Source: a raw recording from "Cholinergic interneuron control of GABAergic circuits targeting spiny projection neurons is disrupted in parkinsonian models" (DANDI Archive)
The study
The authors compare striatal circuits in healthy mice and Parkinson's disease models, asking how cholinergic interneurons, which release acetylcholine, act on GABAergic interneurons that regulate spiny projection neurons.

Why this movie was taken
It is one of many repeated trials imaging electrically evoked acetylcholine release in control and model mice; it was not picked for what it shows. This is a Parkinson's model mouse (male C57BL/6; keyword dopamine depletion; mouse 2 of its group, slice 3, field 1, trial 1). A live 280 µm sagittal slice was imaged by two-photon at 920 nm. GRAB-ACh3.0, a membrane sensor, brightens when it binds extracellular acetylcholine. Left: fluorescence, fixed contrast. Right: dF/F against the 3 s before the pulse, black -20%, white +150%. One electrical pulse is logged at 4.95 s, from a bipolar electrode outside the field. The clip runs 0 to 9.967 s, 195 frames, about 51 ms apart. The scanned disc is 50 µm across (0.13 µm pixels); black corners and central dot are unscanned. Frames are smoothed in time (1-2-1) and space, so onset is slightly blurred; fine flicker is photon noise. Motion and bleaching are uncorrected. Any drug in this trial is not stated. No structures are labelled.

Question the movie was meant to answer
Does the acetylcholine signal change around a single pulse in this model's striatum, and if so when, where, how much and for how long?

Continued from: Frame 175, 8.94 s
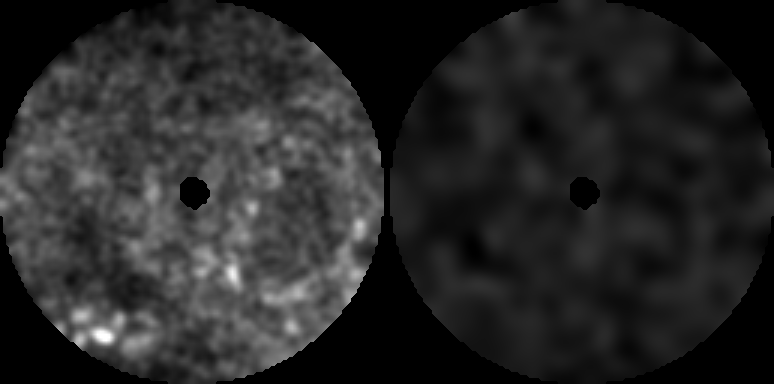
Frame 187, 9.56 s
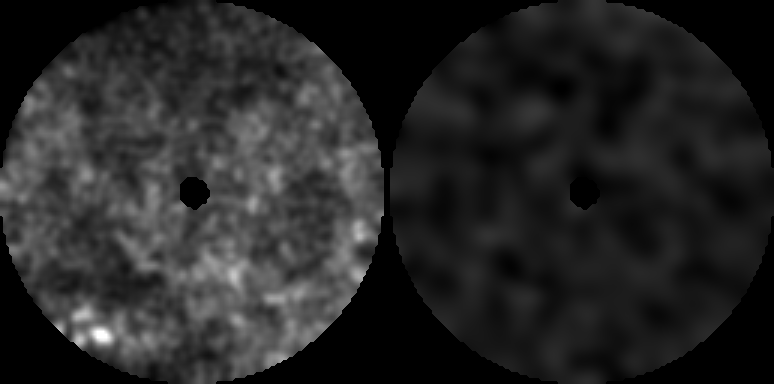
Acetylcholine stays at about its resting level through 9.56 s, 4.6 s after the pulse, and the axons show no late synchronous release. GRAB-ACh3.0 reads a few points below zero, in line with the slow slide already under way before the pulse. The dark patch near the bright clump at 8.94 s is gone by 9.04 s, as expected for noise rather than a local fall in acetylcholine.

In this field, then, one pulse evoked one widespread but uneven transient: it peaked at a field average of about 54% dF/F, with much of the neuropil at 55-65%, about 0.1 s after the pulse, halved about 0.23 s later and was close to baseline by about 1.4 s. Dopamine-depleted striatum here can still release acetylcholine synchronously and clear it. Whether release, clearance or resting tone is altered needs groups of control slices, and the GABAergic interneurons' response remains unseen.

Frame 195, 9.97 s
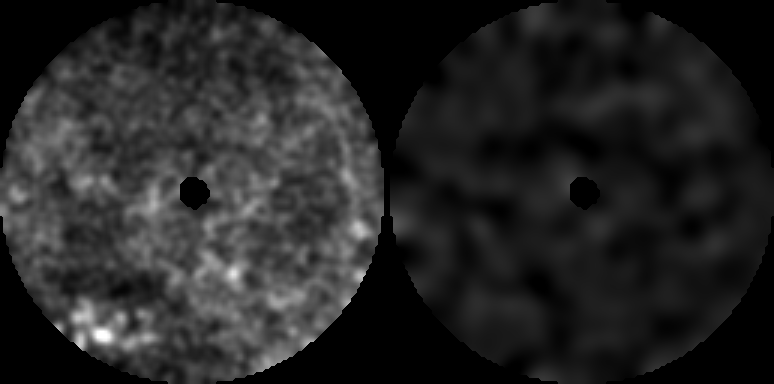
Acetylcholine stays at about its resting level to the end of the recording, 5 s after the pulse, with no late synchronous release from the axons. GRAB-ACh3.0 still averages around zero or a few points below. A dark patch near the scan centre at 9.81 s has broken up by 9.92 s, and a faint band there in the last two frames is no larger than flicker. The final frame has no successor to be smoothed with, which may be why its mottling looks a little stronger.

The quiet ending adds no new response, but it leaves open how the pulse drove release. I have described direct excitation of cholinergic axons as the likely route; the electrode probably also excited glutamatergic fibres, which could recruit cholinergic interneurons synaptically within milliseconds. At 51 ms per frame, the two routes cannot be separated here, and blocking glutamate receptors would be the test.

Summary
In striatum, the branched axons of cholinergic interneurons release acetylcholine across the neuropil. It acts through nicotinic and muscarinic receptors until acetylcholinesterase and diffusion remove it. From 0 to about 4.8 s this slice stayed at rest: GRAB-ACh3.0 showed only shifting flicker, which would hide unsynchronised release or steady tone, on a slow slide of about 1 point per second that bleaching or settling probably explains. A faint lift at 4.88 s is probably the response blurred backward by smoothing. Around the 4.95 s pulse, acetylcholine rose across most of the field within one or two frames. The centre led the margin, but it does so in control and model trials alike, so scan timing explains that better than a travelling front, and many scattered axonal sites probably released together. The signal peaked near 5.03 s, then faded largely in place, halving by about 5.27 s (time constant about 0.35 s) and nearing baseline by about 6.4 s. That decay combines transmitter clearance with sensor unbinding, so free acetylcholine probably fell faster. No second synchronous release appeared through 9.97 s. Neither interneuron spiking nor the downstream GABAergic response was recorded.

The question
Yes, acetylcholine signal changes around the pulse, and this movie shows that clearly for one trial. Frames at 4.88-5.03 s show onset and peak: a field average of about 54% dF/F roughly 0.1 s after the pulse, with much of the neuropil at 55-65% and patches near 100%. Frames at 5.09-5.81 s show decay, from about 40% at 5.14 s to 6-7% at 5.81 s; by 6.37 s the tissue is within flicker of baseline. The rise is widespread but weaker around the centre (about 40%) and nearly absent at the bright clump and beside it. The 51 ms sampling with smoothing limits timing. Whether depletion alters release or clearance is not answered: one control-mouse trial of the set peaked at about 77% and halved in 0.24 s, but four other model trials peaked at 62-92% and halved in 0.15-0.26 s, so single trials differ too much to decide.

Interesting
1. A region about 13 µm across, including the bright clump, stayed near baseline while its neighbours rose (4.98-5.14 s). Its fluorescence is at or above the field average, so an empty vessel or a lack of sensor is less likely than autofluorescent material or sensor held inside a cell. In mouse cortex, lysosomes of glia and endothelial cells can autofluoresce from 3 months of age [PMC10067636]. I am confident of the missing response but unsure of its cause. Saturating acetylcholine, a receptor blocker and an emission spectrum would separate these.

2. Tissue around the centre responded at about 40%, against 55-70% farther out, although its resting fluorescence was not low and other fields of the set show no such weak centre. Sparser or less recruited cholinergic axons are a guess. Repeated trials with the field shifted, and labelled cholinergic axons, would test it. The rounded dim area thought to be a soma lies outside this zone and responded fully, at about 60%.

3. Acetylcholine showed no clear undershoot or rebound after the transient. The interneurons' post-activation pause may be weak or absent in this dopamine-depleted slice; in other work the pause is promoted by D2 receptors and is lost in parkinsonian animals made dyskinetic by chronic L-DOPA [PMC12187130]. The slow slide, a low resting tone or noise could hide an undershoot, so confidence is low. Cell-attached recordings with imaging, in control and depleted slices with and without D2 drugs, would test this.

